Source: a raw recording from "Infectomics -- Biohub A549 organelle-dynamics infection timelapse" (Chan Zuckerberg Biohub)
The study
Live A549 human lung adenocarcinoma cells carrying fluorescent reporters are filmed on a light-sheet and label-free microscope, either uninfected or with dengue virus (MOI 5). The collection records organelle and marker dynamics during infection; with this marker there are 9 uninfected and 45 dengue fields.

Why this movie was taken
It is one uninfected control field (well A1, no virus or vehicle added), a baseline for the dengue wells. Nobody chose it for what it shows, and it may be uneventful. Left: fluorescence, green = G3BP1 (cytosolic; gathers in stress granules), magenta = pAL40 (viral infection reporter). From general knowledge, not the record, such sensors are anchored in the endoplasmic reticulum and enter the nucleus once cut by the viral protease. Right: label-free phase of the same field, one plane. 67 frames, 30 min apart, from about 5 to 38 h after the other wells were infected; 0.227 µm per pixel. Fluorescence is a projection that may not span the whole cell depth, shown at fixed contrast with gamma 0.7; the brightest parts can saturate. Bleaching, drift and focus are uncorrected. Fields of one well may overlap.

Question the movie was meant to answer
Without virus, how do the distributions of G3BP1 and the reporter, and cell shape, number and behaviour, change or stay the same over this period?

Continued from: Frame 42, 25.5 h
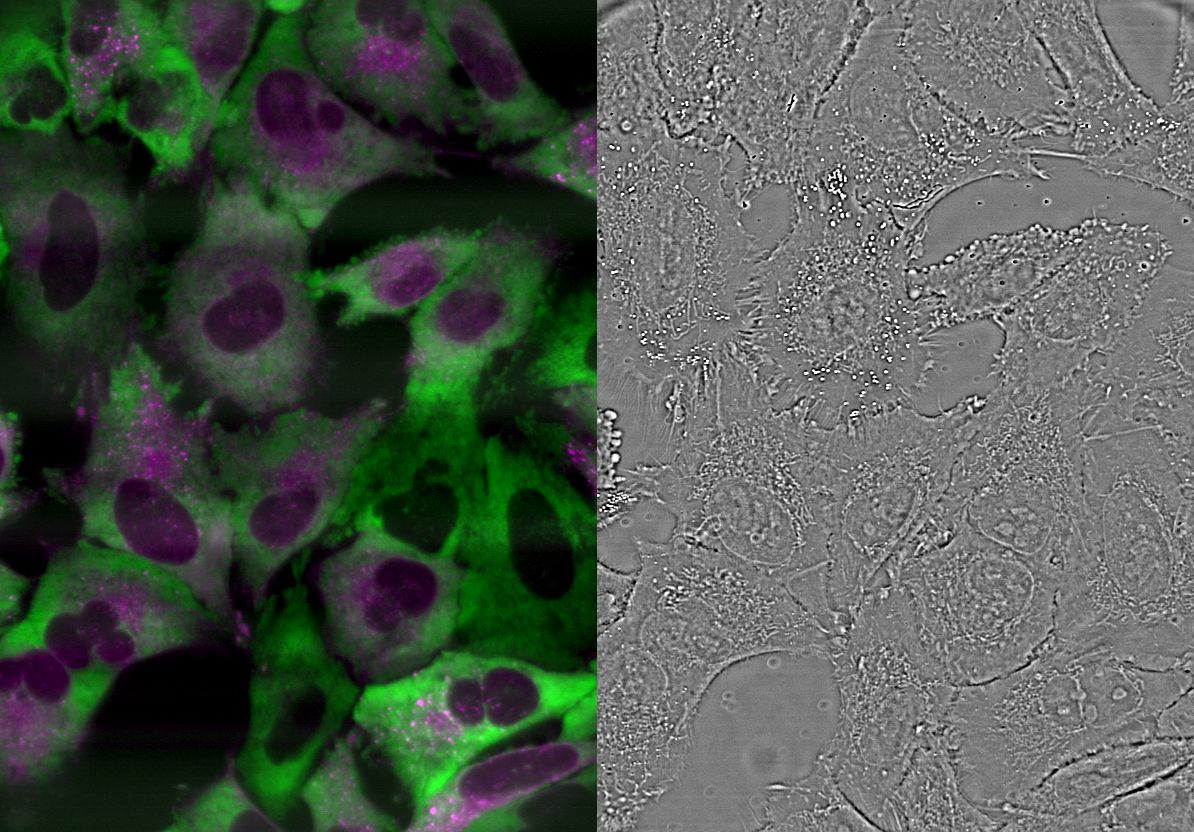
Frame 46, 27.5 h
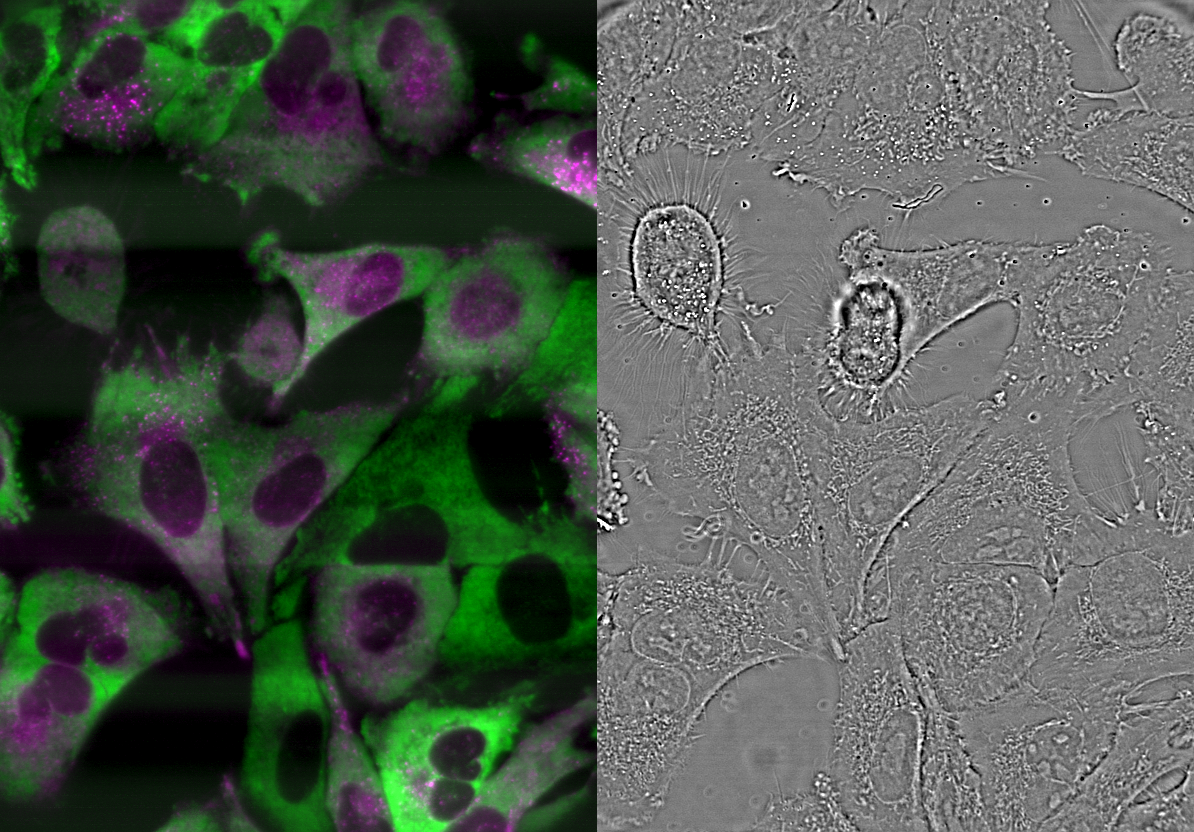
Both broad flat cells have rounded up, most likely to divide. The central one narrowed through 26.5 h, drew in by 27.0 h, and by 27.5 h is a compact, slightly waisted body. The left-hand one stayed spread, with a clear nucleus, until 27.0 h, then rounded within 30 minutes. Both sit on radial retraction fibres, and G3BP1 now crosses their middles with no clean nuclear void, as expected after envelope breakdown. With no daughters yet, strong contraction remains possible. Their modest signal may reflect height beyond the projection.

As the central cell withdrew, the bridging cell stopped blebbing and stretched into a triangle, still touching it. Upper cells pushed ruffled fronts into the open space. The upper-left daughters' nuclei have become smoother, supporting a temporary post-mitotic shape.

A G3BP1-rich cell pulled back from its reporter-bearing neighbour, opening a gap, and its nucleus rounded. G3BP1 remains diffuse, without clear stress granules.

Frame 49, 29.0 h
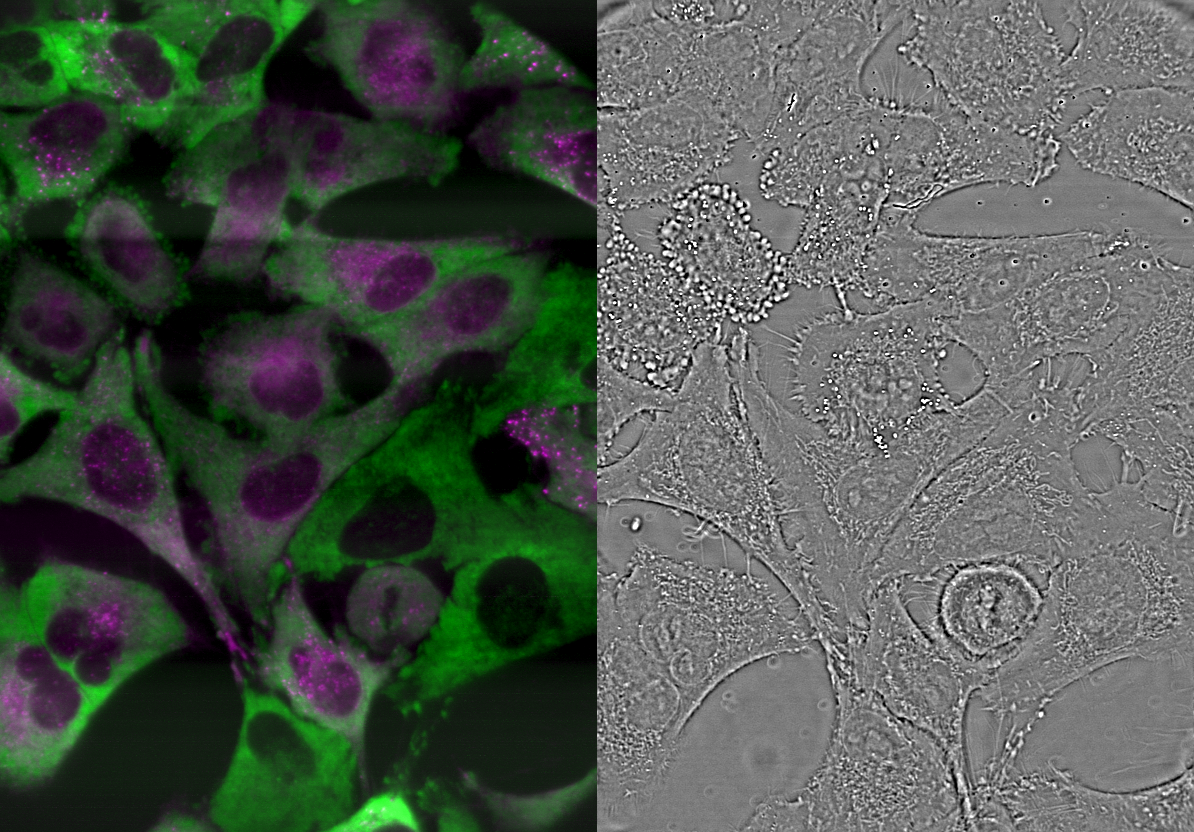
Both flat cells have divided, confirming that their rounding was mitotic. The central one split first: by 28.0 h two blebbing daughters lay in its place, while the left-hand cell was still round on retraction fibres. It gave two blebbing bodies by 28.5 h. All four daughters now show G3BP1-poor compartments, consistent with re-formed nuclear envelopes. The central pair is spreading, its lower member with a lobed nucleus, while the later pair still blebs strongly, so its marginal G3BP1 beads are probably blebs rather than stress granules.

The reporter-bearing cell wedged among the G3BP1-rich cells is now entering mitosis. It drew in and lost its clear nuclear void by 28.5 h, then rounded. A narrow G3BP1-free bar across its middle is probably a metaphase plate seen edge-on, its chromosomes excluding the protein.

The brightest G3BP1 cell mostly moved out of view, and a reporter-rich neighbour broadened beside the space; puncta over that cell's nucleus probably reflect overlap. Elsewhere G3BP1 stays diffuse.

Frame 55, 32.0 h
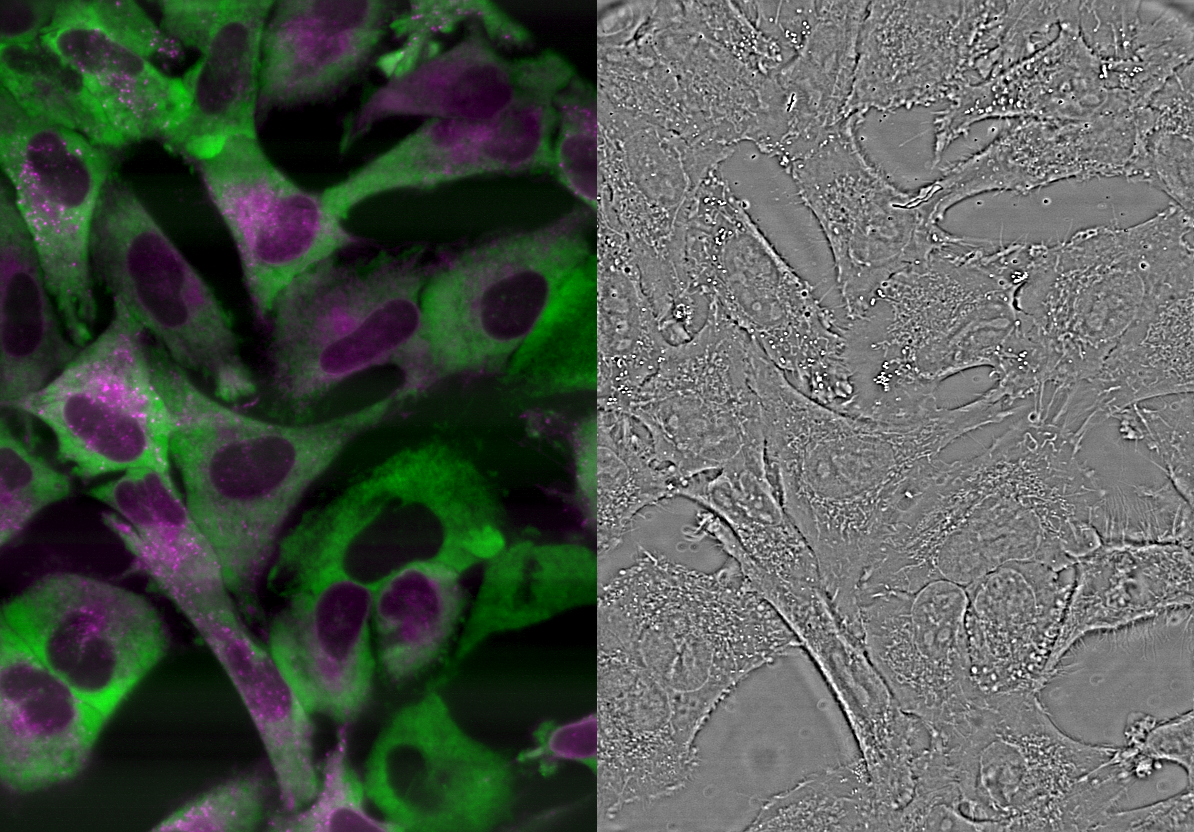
The layer is still dividing and re-spreading, with no stress response. The wedged cell's metaphase plate did resolve into division: two rounded daughters were present by 29.5 h with G3BP1-poor nuclear compartments, and they flattened between their neighbours, their nuclei becoming lobed. At the lower field edge, two touching, blebbing bodies rich in reporter appeared at 29.5 h, showed two rimmed, lobed nuclei at 30.0 h and had flattened by 31.0 h, probably daughters of a division out of view. Reporter crowding over their compact centres at 29.5 h gave way to clear nuclei, so it was overlap, not nuclear entry.

The tailed cell on the left divided too. It was compact and lacked a clear nuclear void at 30.0 h, formed two bodies by 30.5 h, and had two nucleated daughters by 31.0 h. One daughter stretched toward a reporter-rich cell, which had itself elongated and moved upward, so they now meet end to end. A G3BP1-rich cell went from a clear interphase nucleus at 31.5 h to a contracted body at 32.0 h with a narrow G3BP1-poor bar across its middle, probably a metaphase plate seen edge-on.

The left flat cell's daughters stopped blebbing, and the lower central daughter's lobed nucleus became a smooth oval, again showing that lobing can be transient. G3BP1 elsewhere remains diffuse. Reporter remains mainly cytoplasmic.

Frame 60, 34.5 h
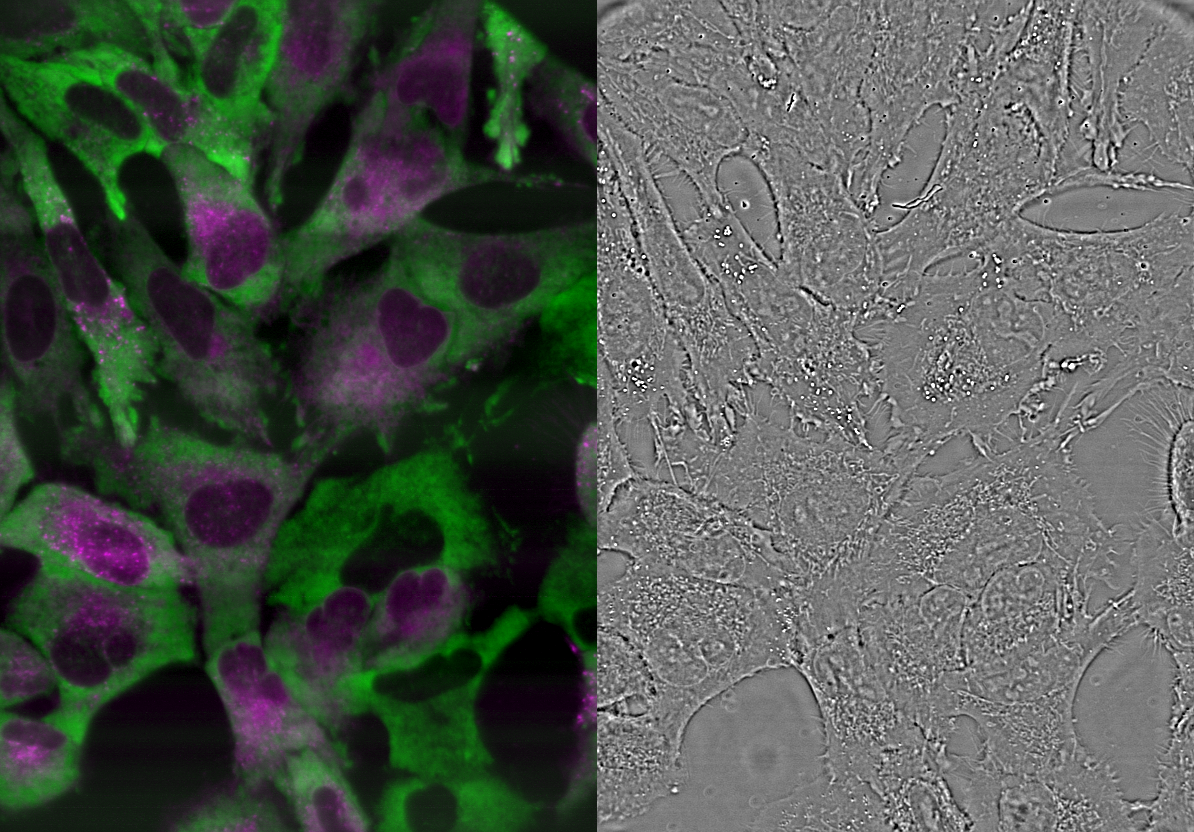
The layer keeps dividing and reshuffling, with no sign of stress. The G3BP1-rich cell with the metaphase plate did divide: two separate cells with G3BP1-free nuclei were present by 32.5 h. So it passed from interphase nucleus to two new nuclei within an hour. One stayed beside the wedged pair, its nucleus lengthening, while its sister shifted toward the field edge.

At the lower left, a reporter-bearing cell rounded by 34.0 h, with an irregular G3BP1-poor bar across its middle like a metaphase plate, and two bodies lie there now, so it has divided. The lower of the two slender cells also contracted at 34.0 h but kept a sharp, elongated G3BP1-free nucleus, then elongated again. An intact nucleus favours contraction over mitosis, though a sister out of view cannot be wholly excluded. A cell at the opposite edge has just drawn in onto long retraction fibres.

The upper-left punctate cell migrated along its neighbours: its ruffled front led, its puncta followed, and its nucleus advanced fastest after 34.0 h.

The lower central daughter's smoothed nucleus is notched again, and the wedged pair's nuclei have become more lobed, supporting continuing interphase deformation. G3BP1 stays diffuse; reporter puncta over compact cells' nuclei probably reflect overlap.

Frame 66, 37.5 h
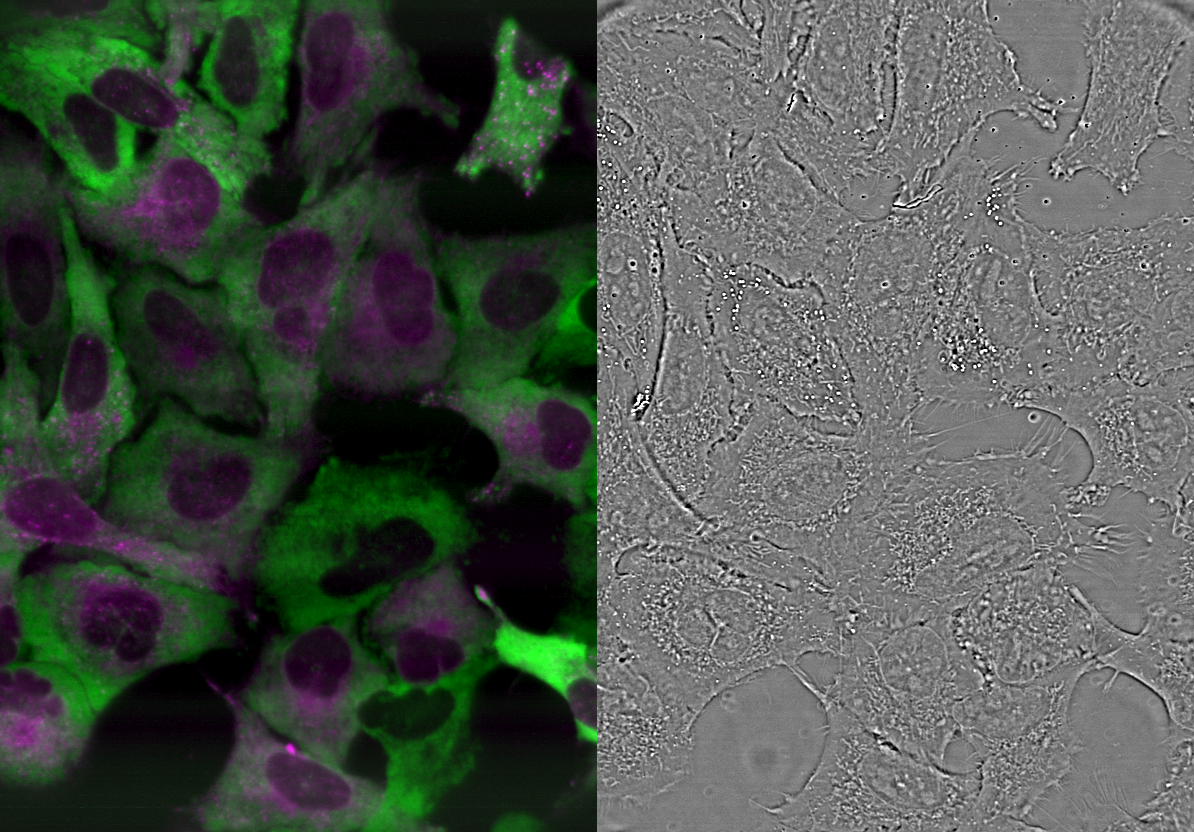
The cells continue crawling, with no stress response. The edge cell that had drawn in onto retraction fibres re-spread by 35.0 h behind a blebby front, reached its upper neighbours with a thin process by 36.5 h, then retracted, leaving a gap spanned by fibres. It has one notched nucleus and no visible sister, so contraction or an out-of-view division both remain possible. A very bright G3BP1 cell pushed in from the same edge after 36.5 h and now touches the wedged pair.

One upper cell slid down between its neighbours. A small round G3BP1-poor compartment beside its main nucleus has its own closed reporter rim at 36.5–37.0 h, so it is probably a micronucleus or a thinly joined lobe. In the upper slender cell, a straight reporter line crossed the nucleus at 35.0–36.0 h and then shrank to a spot at its edge. It was probably ER-continuous membrane lining a fold in the envelope, another sign of nuclear deformation. The wedged pair's left nucleus smoothed while the right stayed lobed.

The upper punctate cell spread in open space, studded with bright spots. These are reporter spots, while G3BP1 in the same cell stays smooth, so they are vesicles or aggregates, not stress granules. Elsewhere G3BP1 remains diffuse, and uninfected reporter still forms mainly cytoplasmic puncta, with variable weak nuclear signal.

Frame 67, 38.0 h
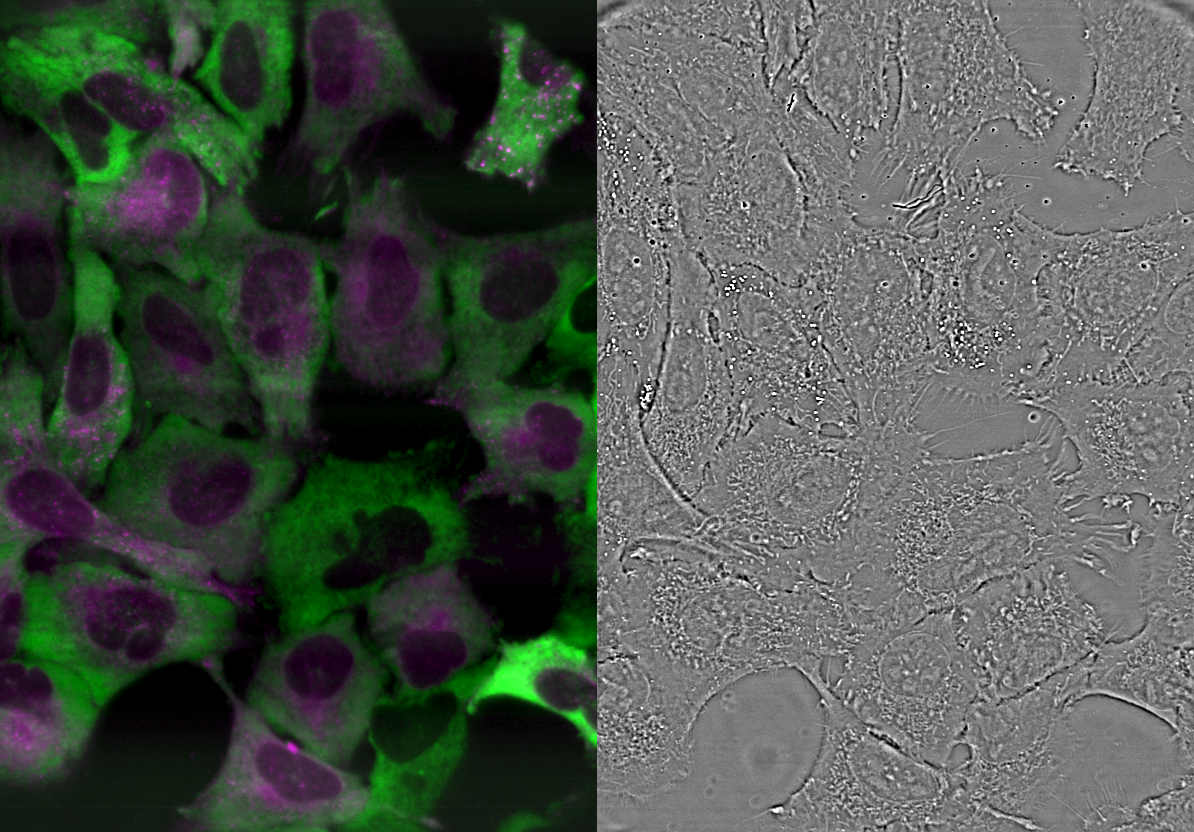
The cells end the series still crawling and reshaping, with no sign of stress. The very bright G3BP1 cell moved farther in from the field edge: its thin, reporter-tipped process withdrew as its body broadened against the wedged pair, and its nucleus followed into view. The upper cell that had slid down between its neighbours released its upper extension, leaving retraction fibres and a G3BP1-containing scrap in a widened gap. Its small compartment now presses against the main nucleus but still reads as a distinct dark body, so a micronucleus and a thinly joined lobe both remain possible.

The notched edge cell's nucleus became more deeply lobed, while the large G3BP1-rich cell's nucleus gained a small bump, again probably under cytoskeletal tension.

The punctate cell keeps its reporter spots over smooth G3BP1, and G3BP1 elsewhere stays diffuse. Over 33 hours, uninfected cells divided, migrated and deformed their nuclei without developing widespread stress granules, while reporter remained mainly in cytoplasmic puncta, an ER-like haze and nuclear rims, with variable weak nuclear signal. Dengue effects must be judged against this lively baseline.

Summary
In unstressed A549 cells, G3BP1 stays dispersed in the cytosol, and an intact nuclear envelope keeps it out of the nucleus. That makes it a guide to division: the G3BP1-free void disappears as a cell rounds up, chromosomes sometimes show as a dark bar, and the void returns as daughter nuclei re-form. The angular cell divided by 5.5 h and had nuclear compartments by 6.0 h. Upper-edge daughters appeared at 11.0, 12.0 and 25.0 h. Both broad flat cells rounded by 27.5 h and had divided by 28.5 h. The wedged cell divided by 29.5 h, the tailed cell by 30.5 h, a G3BP1-rich cell by 32.5 h and a lower-left cell by 34.5 h. Where the interval was caught best, interphase nucleus to two new nuclei took about an hour (31.5–32.5 h).

Between divisions, cells crawled by protrusion, nuclear translocation and rear release. Some tails recoiled suddenly (16.5, 22.0 h) and others withdrew gradually (23.5–24.5 h). Nuclei rocked back and forth, lobed and smoothed, probably under cytoskeletal tension. The sparse layer became more crowded, but gaps remained at 38.0 h. No widespread stress granules formed, and reporter stayed mainly cytoplasmic.

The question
The movie answers partly. G3BP1 distribution is clear: diffuse and nucleus-excluded throughout, apart from one isolated focus in one cell (faint at 6.5 h, clear at 8.0–9.5 h, last seen at 12.0 h). The late punctate cell's spots are reporter only, over smooth G3BP1. Interior G3BP1 spots numbered 0–1 in the frames sampled here, against 8–27 from 12 h onward in a dengue field of the same plate. Cell number rose from about 20 to about 27 in view, and cover from roughly 40% to 56% by 25–26 h, then about 50%; migration and field drift (about 13 µm in all between 24.5 and 25.5 h) also contributed. Shapes changed constantly, and mitotic rounding was brief.

Reporter did not accumulate in nuclei: the typical nuclear-to-perinuclear ratio stayed near or below 1 with no upward trend, whereas in the dengue field it reached about 9 by 15.5 h and about 11 by 19.5 h. A related ER-anchored dengue reporter likewise stayed out of the nucleus in mock-infected cells (PMC9640912). Bright reporter puncta fell from about 630 to about 150, leaving a more reticular haze and nuclear rims. In another field of this well they fell and then partly recovered, so bleaching, focus and cell turnover prevent calling this biological. One field cannot establish rates or variation between wells.

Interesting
1. Interphase nuclei lobe and smooth reversibly, as in the left-hand flat cell (19.0–21.5 h), and the central flat nucleus turned about 45° one way and back (19.0–20.5 h). Soft nuclei under changing cytoskeletal force are likely; the reversibility is well supported, the cause is not. Label DNA and lamin A/C, then inhibit myosin or depolymerise microtubules. The DNA label would also test whether the upper sister's lobes, and a small rimmed compartment beside an upper-layer cell's nucleus (18.0–27.5 h), reflect mis-segregation.

2. The angular cell's daughters kept their parent's high-G3BP1, low-reporter state for many hours. Inherited expression, perhaps from separate transgene integrations, is plausible; I am fairly confident of the pattern, less of the mechanism. Track lineages and quantify both signals per cell. Reporter-poor cells could be missed as infected.

3. Reporter occupies two pools. Nuclear rims and a reticular haze fit the ER; puncta look too compact for it, so lysosomal delivery or aggregation is possible, with low confidence. Co-label ER and lysosomes, and block lysosomal degradation. In one slender cell a reporter line crossed the nucleus (35.0–36.0 h), probably lining an envelope fold; a lamin label would test that.

